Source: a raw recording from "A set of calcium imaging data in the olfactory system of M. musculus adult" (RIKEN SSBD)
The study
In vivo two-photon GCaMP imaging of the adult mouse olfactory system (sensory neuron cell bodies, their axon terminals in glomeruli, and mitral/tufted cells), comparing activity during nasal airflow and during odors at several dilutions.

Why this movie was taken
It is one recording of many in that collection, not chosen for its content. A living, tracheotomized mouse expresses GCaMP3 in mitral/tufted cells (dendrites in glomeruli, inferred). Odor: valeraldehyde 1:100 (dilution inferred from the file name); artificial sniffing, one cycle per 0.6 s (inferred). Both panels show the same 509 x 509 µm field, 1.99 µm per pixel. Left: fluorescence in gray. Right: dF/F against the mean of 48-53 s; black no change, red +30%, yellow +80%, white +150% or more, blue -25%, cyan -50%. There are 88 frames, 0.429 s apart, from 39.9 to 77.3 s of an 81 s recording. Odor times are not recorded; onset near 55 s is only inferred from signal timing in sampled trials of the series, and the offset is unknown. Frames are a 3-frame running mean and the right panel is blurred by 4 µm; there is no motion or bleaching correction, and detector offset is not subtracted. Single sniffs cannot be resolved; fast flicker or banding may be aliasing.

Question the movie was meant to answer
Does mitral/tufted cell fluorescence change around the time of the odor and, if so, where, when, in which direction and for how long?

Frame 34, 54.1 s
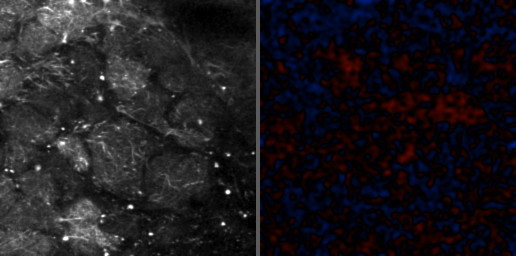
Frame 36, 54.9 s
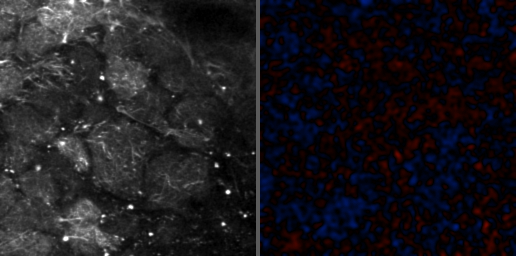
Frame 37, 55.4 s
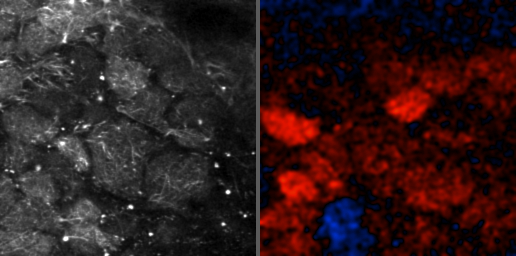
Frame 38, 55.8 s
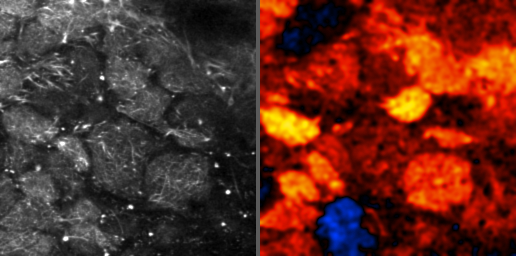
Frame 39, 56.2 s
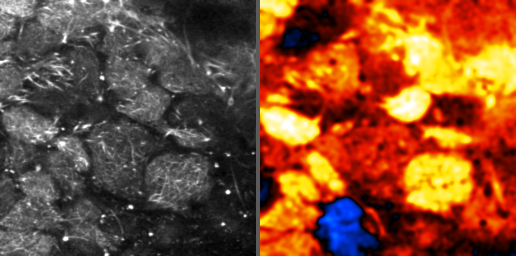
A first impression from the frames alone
Suppression starts as early as excitation and is close to full depth almost at once. Seen: the glomerulus is weakly down at 54.9 s, about 10% down at 55.4 s when the first excitation appears, and slightly more than 20% down by 56.2 s, with sharp borders. Inference: because each frame averages three, a roughly linear three-frame fall is what a nearly step-like drop would look like. Suppression recruited through excited neighbors should lag excitation somewhat, and calcium indicators generally report falls more slowly than rises. So such an early fall may favor direct loss of sensory drive, for example odor antagonizing a tonically or airflow-active receptor, or very fast presynaptic inhibition. Caveat: a flicker-sized dip at the same place at 53.7 s means the 54.9 s value may be chance.

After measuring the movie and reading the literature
An odor mutes one glomerulus from its first sniff
One cluster of output-neuron dendrites in the mouse smell center that pulses with every puff of air loses more than half of that pulse during an odor, with the loss visible in the first odor sniff, in three of three recordings of the same spot.

Untested first: the cause cannot be settled here. There is no imaging of sensory terminals, no blocker, and no blank-air or other-odor control. Everything below concerns one glomerulus, in three of three trials of one field.

Mitral/tufted dendrites in some glomeruli pulse with each artificial sniff before any odor. The question is whether one of them, at the lower edge, is switched off as early as its neighbors are switched on.

The early fall is real. It is present in the first displayed frame with excitation, has a sharp border, reaches about -25%, and recurs in both other trials. A blind search found no other glomerulus that falls this early.

The display misleads in two ways. It averages three frames, which spreads any fall into a ramp, and it draws each frame top to bottom in about 0.43 s, so this low-lying glomerulus is sampled about 0.24 s after excitation starts higher up in the main movie. I inverted the average and timed each row; a simulation recovers known timing. A strong 1.67 Hz oscillation then appears, the expected 0.6 s sniff cycle. It accounts for the dip at 54.9 s, which is not an onset in the main movie; in trial 7 a slightly earlier start is not excluded.

Odor excitation begins near this glomerulus's normal sniff trough and moves with it between trials. At its next samples the glomerulus is 18-32 points below where the sniff rhythm would place it. A joint fit allows it to lead or to lag by up to 0.25 s, and excludes 0.3 s or more; the tight bound comes mainly from one trial. Fall speed is weakly constrained: decay of 0.2-0.5 s fits slightly better than a step, but a step is not excluded. The reader's 'step-like' is thus unproven, not refuted.

During odor the sniff pulse shrinks from about 13 to 5% at the same phase, below every matched pre-odor window, then recovers. Two excited glomeruli keep or increase theirs, so airflow did not fail. Against a simple rule, glomerulus S2 also loses its pulse although its mean first rises.

I infer that the odor removes most of this glomerulus's sniff-locked drive from the first odor sniff. Lost sensory drive would do this, but so would inhibition inside the bulb acting within 0.25 s. The nearest paper opened, PMC8059884, found that glutamate input usually falls with MT calcium; PMC8578712 found MT suppression surviving GABA-B block. Terminal imaging at 28 Hz would decide.

The source is probably Iwata et al. 2017, known only through citations. Left as possibly new is modest: first-sniff onset together with loss of the pulse.

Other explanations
1. Reader's version: step-like fall from direct loss of sensory drive. For: early onset; a step is not excluded (chi2 16.9 vs 12.7). Against: ordinary decay fits as well or better, and timing does not separate sensory loss from bulbar inhibition. As an inference unique to the step: 0.1.
2. Suppression recruited through excited neighbors with a lag of 0.3 s or more. Against: joint chi2 68 at 0.30 s and about 219 at 0.60 s. Likelihood 0.05, since the tight bound rests mainly on one trial. Lateral or feedforward inhibition faster than 0.25 s stays open.
3. Presynaptic GABA-B inhibition. Against: PMC8578712. About 0.1, within the bulbar share.
4. Global loss of airflow at valve opening. Against: E5 and E7 keep or gain sniff modulation in the same frames. 0.03.
5. Motion, focus, bleaching, splicing, saturation. Against: shift at most 0.4 px, no repeated frames, 0.1% saturated pixels, sharp border, reversal, 3/3. 0.02.
6. Averaging, display or inversion artefact. The fall is in the displayed frames, so inversion did not create it; averaging did create the apparent three-frame ramp and hid the pulse, and scan order exaggerates simultaneity. Inversion is exact for the reconstruction but leaves a period-3 pattern estimated from pre-odor frames; simulation recovers truth to about 2-3%. 1.67 Hz fits better than its aliases (main R2 0.80 vs 0.68, 0.42, 0.70). 0.03.

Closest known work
NEAREST: PMC8059884 (passages read): dual glutamate and calcium imaging of MT dendrites; suppressive MT calcium nearly always accompanied by glutamate suppression; respiration-coupled signals and odor-evoked decreases shown. Same: glomerular MT suppression. Differs: suppression filtered at 0.5 Hz in the passages read. Left as possibly new: first-sniff onset together with loss of the sniff pulse at unchanged phase, in one glomerulus.
PMC8578712 (passages read): suppressive MT GCaMP6f responses persist under GABA-B block, eliminated by APV+NBQX. Tests mechanism, not onset.
PMC6597857 (passages read): inhalation-linked MT suppression under artificial inhalation, also with clean air. Differs: inhalation-averaged, slow single inhalations.
PMC13116878 (passages read): basal glomerular activity partly airflow-driven, allowing graded decreases to odor. Differs: no sniff-locked odor timing in passages read.
PMC7335155 (passages read): antagonism and inhibitory responses in mouse sensory neurons; valeraldehyde in its panel. Differs: mixtures, no MT timing. It cites Inagaki 2020, not read.

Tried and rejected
Displayed frame order as latency: rejected, scan order delays S1 by about 0.24 s in the main movie. 54.9 s as onset: rejected (z -1.0, -0.7). 53.7 s flicker as noise: consistent with the aliased sniff oscillation instead. My first-draft claim that ordinary decay replaces the step: narrowed, because a step fits nearly as well. My first simulation assumed complete cancellation and a fixed floor; the fit in a check frees both and finds about 40% of the pulse remaining. S2 and S3 as replicates: rejected, both rise slightly first; a blind search found no second early-suppressed patch. Spectral peaks near 2.33 Hz in short windows (S2, some E ROIs) were treated as trend aliases of the frame rate. S3's phase advance during odor was not pursued. All ten literature searches used; source paper not found. No control movie without odor was available.

